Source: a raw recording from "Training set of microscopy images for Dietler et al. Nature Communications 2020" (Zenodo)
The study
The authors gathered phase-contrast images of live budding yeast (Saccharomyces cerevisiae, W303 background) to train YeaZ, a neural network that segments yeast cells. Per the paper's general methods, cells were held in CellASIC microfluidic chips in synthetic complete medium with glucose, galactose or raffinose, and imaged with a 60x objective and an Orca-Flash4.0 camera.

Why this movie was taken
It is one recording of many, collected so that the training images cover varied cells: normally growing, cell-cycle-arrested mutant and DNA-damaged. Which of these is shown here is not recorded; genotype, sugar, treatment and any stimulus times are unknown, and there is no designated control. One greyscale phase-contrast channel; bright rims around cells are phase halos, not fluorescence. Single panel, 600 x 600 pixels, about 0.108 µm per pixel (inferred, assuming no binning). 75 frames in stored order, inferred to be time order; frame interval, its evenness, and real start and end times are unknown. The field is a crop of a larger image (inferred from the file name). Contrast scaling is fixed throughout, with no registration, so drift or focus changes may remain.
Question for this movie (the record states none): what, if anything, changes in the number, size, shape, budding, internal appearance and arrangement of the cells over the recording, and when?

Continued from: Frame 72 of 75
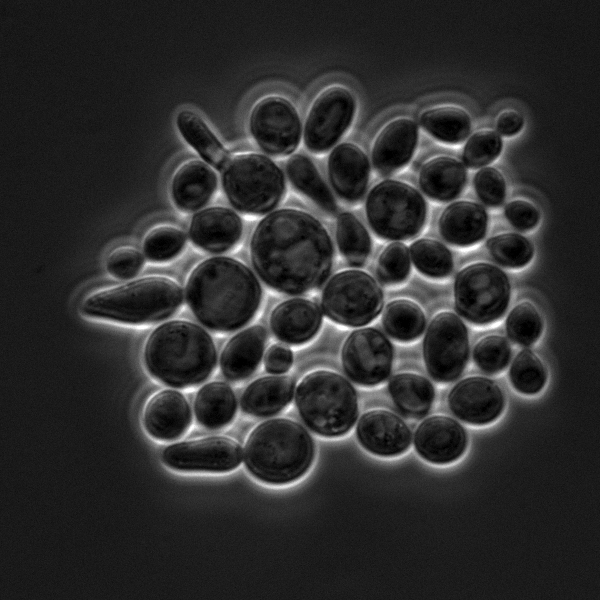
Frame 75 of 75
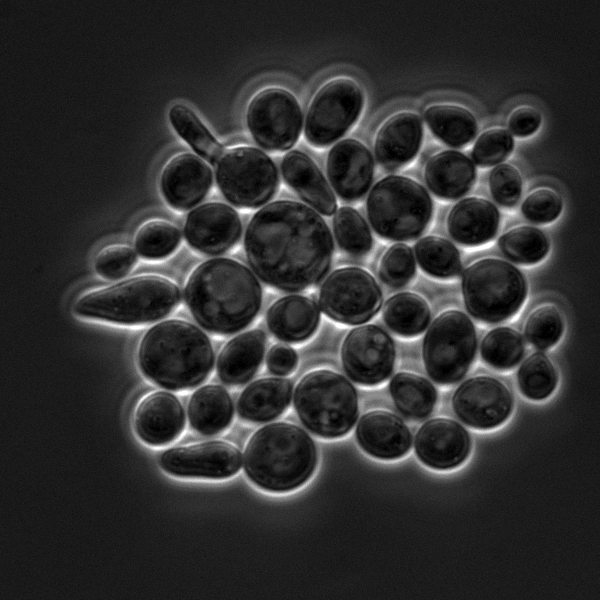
The colony is again putting growth into large cell bodies while no new bud forms, much as in the lull before the burst. The central cell's left neighbour enlarges from about 8.5-9 to over 9 µm, and the right-hand vacuolated cell and upper-right large cell each go from about 6.5 to 7 µm, after holding near 6 µm while buds were filling; the central cell stays near 6.5 µm. No clear new bud has appeared since about frame 67, so a second pause before Start may have begun. Eight frames are no longer than earlier gaps between buddings, though, and phase contrast cannot show which necks have closed. Existing buds still grow: the right-edge one passes 4 µm and the corner one 3 µm. The colony's edges spread outward, and the count stays near 48.

The faint cap on the club-shaped cell's end bud fades by 74, so it was probably a focal overlap. The upper-left and bottom long buds do not change, while the far-left one keeps widening into a teardrop, over 4 µm across near its base, without clearly lengthening.

The right-hand vacuolated cell's lobes merge into one broad pale region by 74, while the far-left cell's lone region lobes by 75. This reversibility makes sustained stress a less likely cause of the lobing. No cell visibly lyses.

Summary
Budding yeast pass Start when G1 cyclin-Cdk1 rises. Cdc42 then directs secretion into a bud, and after cytokinesis the septum is digested so the daughter can leave. This colony ran that cycle unevenly. From frames 1 to about 27 budding was staggered, and the count rose from ten to about 22 bodies while mothers changed little. From about 27 to 47 no new bud clearly emerged. Existing buds grew on, bodies left the colony, reducing it to 18, and nearly all the large cells swelled, probably in G1. At frames 48-53 cells of very different sizes budded almost together, so the hold was probably reversible. Some of their buds grew long, suggesting strong G1 cyclin activity or a late Clb-Cdk1 switch. A second, staggered wave from about frame 59 included the burst's daughters and brought the count to about 48. New buds then stopped at about 67, and several large cells began enlarging again.

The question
The movie answers this partly. Number is clear: ten bodies at frame 1, 19 at 39, about 33 at 57 and 48 at 75, with losses around 19-21 and 31-43. Budding is staggered early, pauses at about 27-47, bursts at 48-53, resumes from about 59 to 67, and is not clearly seen after that. Size and shape change most after the pause begins: most large cells except the central one gain about 0.5-1 µm between frames 39 and 47, long buds appear by 53-57, and several large cells enlarge again to 75. Internally, vacuole-like regions become prominent and repeatedly lobe and merge, though focus contributes. The open cluster becomes a broad, packed layer. Cause, real timing, neck closure and several parentages cannot be determined, because treatment, genotype, frame interval and division markers are missing.

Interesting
1. The pause followed by near-synchronous budding suggests a reversible block before Start, perhaps controlled G1 cyclin expression or a nutrient shift. In other work, pulses of CLN2 from a methionine-controlled promoter make cells bud together regardless of size [PMC4016136], and excess Cln2 gives elongated cells [PMC13721752]; both resemble this movie, but neither is recorded for it. The end of new budding at about frame 67, with mothers swelling again, may be a second hold, though eight frames are too few to be sure. I am fairly confident of the first pause and burst but not of their cause. Whi5 and Myo1 reporters with logged media changes would test it.

2. The central cell's left neighbour grows from about 5.5 µm at frame 39 to over 9 µm at 75, with no bud I can assign to it, while the central cell stays near 6.5 µm. It may have failed Start or polarisation, or cycled with a hidden bud. The enlargement is clear; the budding failure is only moderately likely, because the club-shaped bud's narrow end lies close to it. Z-stacks with Cdc42-activity, septin and nuclear markers would separate these.

3. Long buds have different fates. The far-left bud reaches about 10 µm by frame 60, then widens from about 3 µm to over 4 µm by 75, becoming a teardrop, while the upper-left and bottom ones stay thin and stop lengthening. The first may have switched late to even growth and the others stalled, perhaps in mitosis or at a checkpoint; in other work, polar growth continues while mitotic entry is delayed through Swe1 [PMC2291192]. The shapes are clear, the mechanism speculative. Clb2, nuclear and septin reporters, with SWE1 deletion, would test this.

